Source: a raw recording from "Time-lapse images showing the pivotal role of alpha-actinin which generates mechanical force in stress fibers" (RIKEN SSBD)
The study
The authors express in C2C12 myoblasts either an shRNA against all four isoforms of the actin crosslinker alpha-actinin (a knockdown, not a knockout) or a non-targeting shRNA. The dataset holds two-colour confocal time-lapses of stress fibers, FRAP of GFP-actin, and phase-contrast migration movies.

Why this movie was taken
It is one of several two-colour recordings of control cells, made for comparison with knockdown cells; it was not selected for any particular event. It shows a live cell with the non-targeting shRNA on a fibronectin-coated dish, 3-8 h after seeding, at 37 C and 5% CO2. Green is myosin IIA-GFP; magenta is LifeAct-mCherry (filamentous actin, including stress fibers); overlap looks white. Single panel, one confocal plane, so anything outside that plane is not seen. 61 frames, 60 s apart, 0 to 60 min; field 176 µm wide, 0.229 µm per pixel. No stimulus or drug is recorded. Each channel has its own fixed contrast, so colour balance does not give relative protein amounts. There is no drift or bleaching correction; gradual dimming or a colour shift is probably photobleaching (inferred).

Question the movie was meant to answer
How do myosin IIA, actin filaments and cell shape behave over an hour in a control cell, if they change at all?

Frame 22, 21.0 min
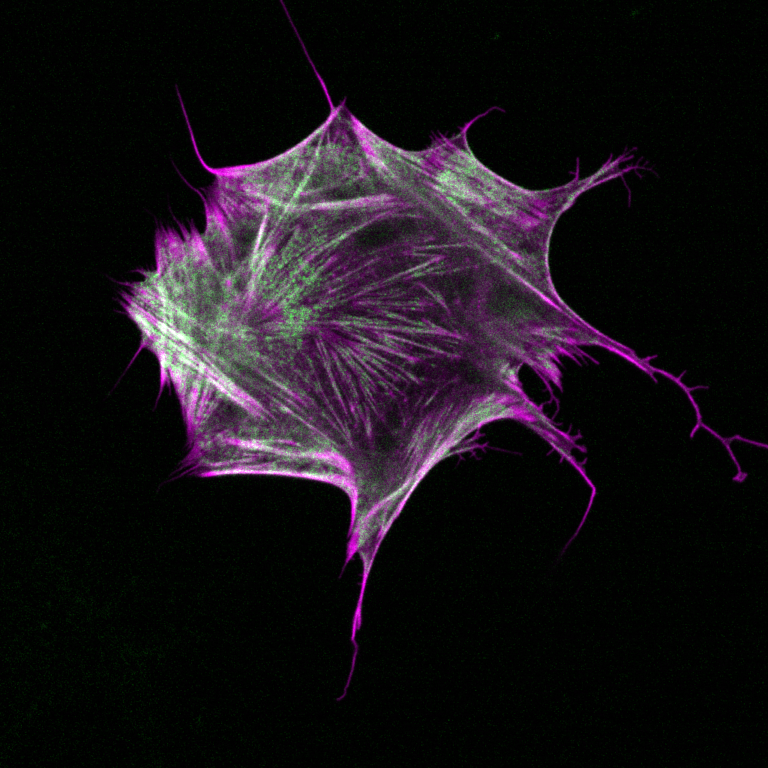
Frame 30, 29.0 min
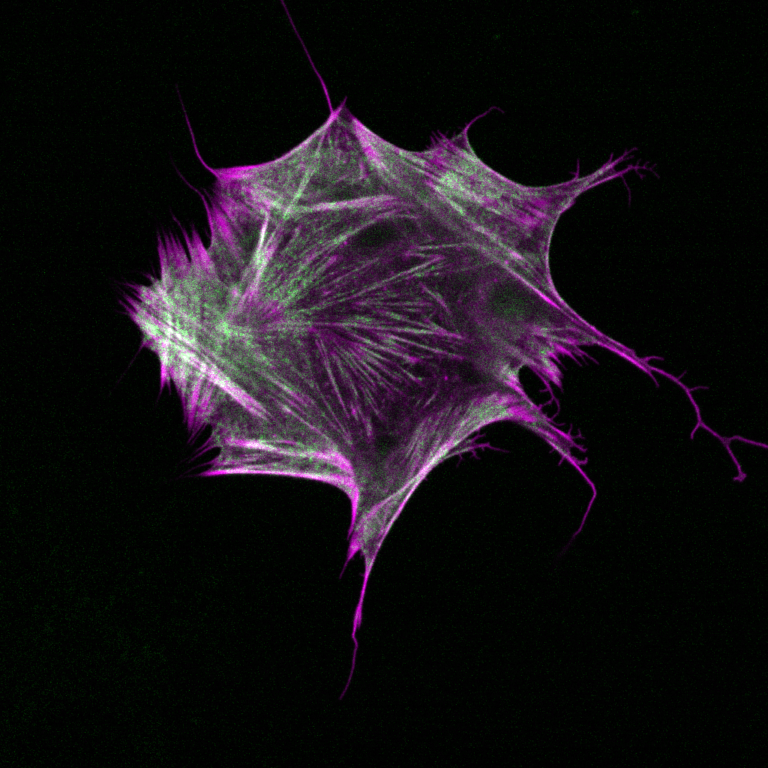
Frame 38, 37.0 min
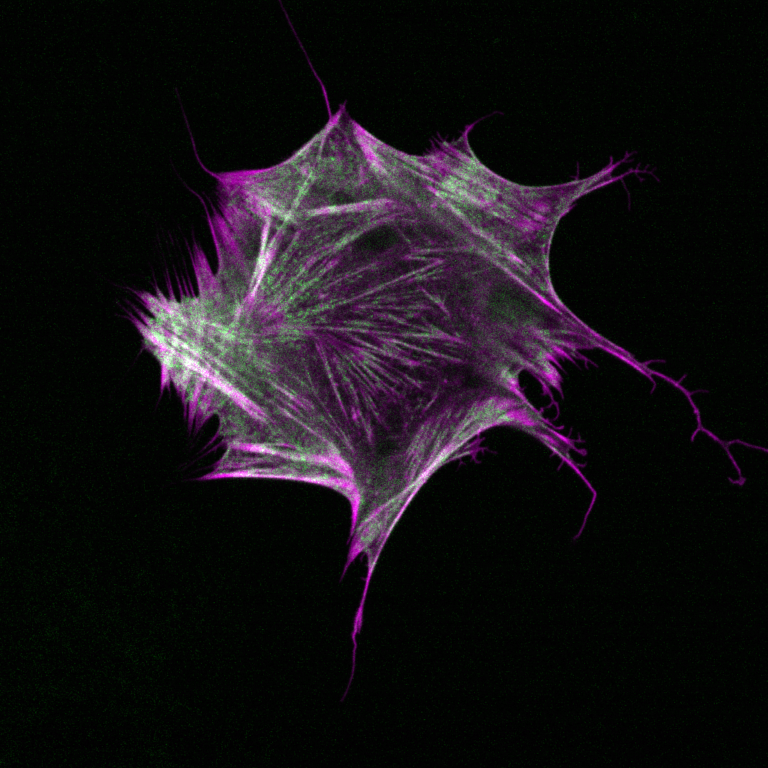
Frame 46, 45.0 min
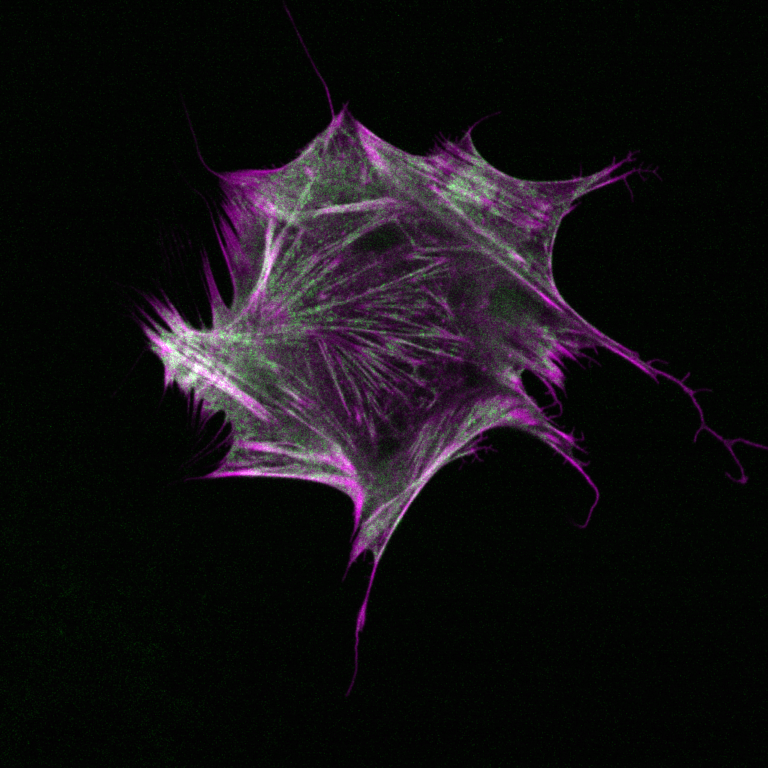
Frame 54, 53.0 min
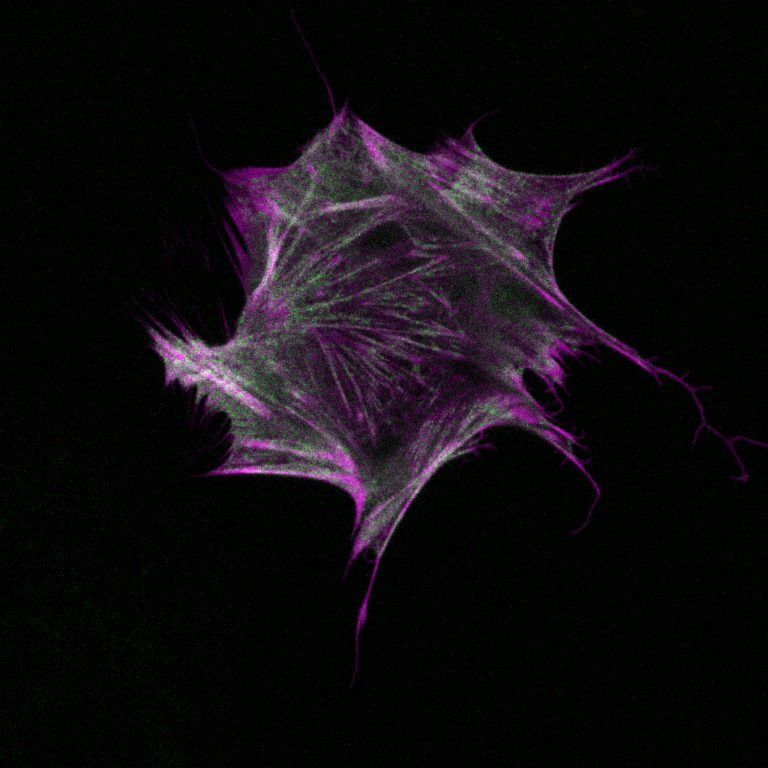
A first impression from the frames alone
One stress fiber slides and shortens while the myosin-bearing fan beside it does not slide. The frames show myosin IIA and LifeAct marks in the flank bundle moving together toward a fixed inner end, at about 0.3-0.4 µm/min late in the hour and fastest at the outer end. The fan also carries punctate myosin rows but keeps its layout. Both share one cytoplasm, and the control should contain alpha-actinin, so crosslinker presence alone does not predict sliding. Inference: the state of the end anchors sets which bundles slide. This would matter for the study, because bundle speed in control cells would depend on whether the bundle belongs to a retracting margin, which could confound comparison with knockdown cells.

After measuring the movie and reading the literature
Fiber bundle shortens as its cell edge retracts
In one normal muscle-precursor cell, a contractile fiber bundle at the left edge shortened, its myosin and actin moving inward together, during the period when that edge pulled back fastest, while thinner fibers in the middle of the same cell hardly moved.

The tests that would show why this bundle moves are missing: no adhesion or alpha-actinin label, no usable stationary marginal bundle, and only one retracting control cell (1 of 1 hour-long movie; 0 of 5 short movies contain such an event). What follows is one case.

A stress fiber is a contractile cable usually held at both ends. If one end gives way, it should shorten toward the end that holds. The left flank bundle behaves like that. After removing stage drift, myosin and actin marks move inward together. They hardly move in the first 20 minutes; after 40 minutes actin speed on a fixed line falls from 0.39 µm/min in the outer part to about zero at the inner end. Tracked marks give 0.2-0.3 µm/min, and travel up to 9-10 µm in the hour near the outer end against less than 1 µm at the inner end. So the bundle is not a sliding rigid rod; it shortens, about 1% per minute on average, most steeply toward the inner part. Its speed follows area loss at that flank (r = 0.90, autocorrelated bins), and thin actin strands are left behind.

The central fan has a median speed of 0.00-0.01 µm/min, and an artificial 0.3 µm/min shift was detected there. A few fan features do creep, at up to about 0.08 µm/min. The observation stands, with corrections: the quoted speed applies only late and in the outer part, and neighbouring flank lines move too.

The interpretation is only partly supported. The association with a retreating margin is seen. Cause is not, and some results speak against it: the edge was already losing area before the bundle moved, and in the lower bundle, which also retreats, actin moves much less than myosin. The fan is a poor control: thinner, dimmer in myosin and probably under the nucleus, where published cortical fibers contract less. Knockdown centers are slow too, though their actin medians overlap the periphery. On two of four peripheral lines in one knockdown cell, the interior moves while the outer part looks still, which suggests release is not required, but those correlations are modest.

The nearest opened work links edge retraction, inward actin flow and adhesion disassembly; the source group's review reports faster flow after alpha-actinin loss; the primary paper was not found. What remains is a clear single example of a known kind, and a modest caution: note margin retreat when comparing bundle speeds.

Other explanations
1) Different fiber class, probably as a contributor (about 0.5). For: the fan is thin, in a rounded zone of low myosin floor as expected under a nucleus (nucleus not labelled); published cortical stress fibers lie mainly beneath the nucleus and contract less; flank signal per area is 3.0-3.8 times the fan's in myosin and 2.0-2.4 in actin (display units). Against: the flank bundle itself was nearly still for 20 min; in knockdown cells the actin medians of centre and periphery overlap (KD2 0.039 vs 0.024-0.039; KD1F 0.028 vs 0.027-0.066), so a slower centre is clear only in part of the data.

2) Local rise in contractility drives both events (about 0.35). Flank/fan myosin ratio is 3.4, 3.5, 3.8, 3.0 at 0, 20, 38, 55 min: a small rise near onset that neither supports nor excludes it, in a fixed box partly emptied late.

3) Local alpha-actinin difference: untested.

4) Drift, sideways sweep, bleaching as the cause: rejected.

5) Anchor release necessary for sliding: disfavoured, weakly. On 2 of 4 peripheral lines in KD1F (0 of 1 clearly in KD2) interior material moves at about 0.2-0.4 µm/min with the outer line near still; several of these correlations are only 0.3-0.55, the best 0.73-0.82, and no adhesion was imaged.

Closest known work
Nearest: PMC12642665 (opened, passages). At retracting edges, retrograde actin flow is faster at disassembling than at stable adhesions, and edge retraction is proposed to raise that flow. Same: margin retreat goes with inward actin motion and adhesion loss. Differs: adhesions imaged by TIRF speckle microscopy and modelled. Left as new: only a single C2C12 example of a whole bundle with myosin and actin speed profiles beside a still fan.

PMC11347286 (opened, partly read): same group and system; alpha-actinin slows flow along stress fibers. Differs: compares genotypes, not bundles within one control cell.

PMC7877910 (opened, passages): cortical stress fibers under the nucleus, thin, less contractile, alpha-actinin-decorated. Differs: other cell types, no paired retraction.

PMC4714978 (search result only, not opened): ventral fibers form from arcs and apply tension to end adhesions.

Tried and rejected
Uncorrected PIV gave the fan a uniform 0.1 µm/min, which was stage drift. The threshold for the flank tip was noisy, so flank area was used; area covers the whole left region, not just the bundle's end. Tracks on other marginal bundles (lower, right diagonal, lower-right arc, right-edge arc) wandered, many by 1-4 µm, because smooth bundles give little along-fiber contrast; they are not used, so no stationary marginal bundle serves as matched control. Whole-cell PIV medians do not separate control from knockdown.

Could processing have made the result? The file is an 8-bit, downscaled single plane with per-channel contrast; kymographs average a 9-pixel strip and smooth over about a minute. Averaging could hide very small or opposing fan motion and blunt gradients, but would not create joint inward motion of two channels seen by both kymographs and tracking. Focus change or out-of-plane tilt cannot be excluded as altering apparent speed.

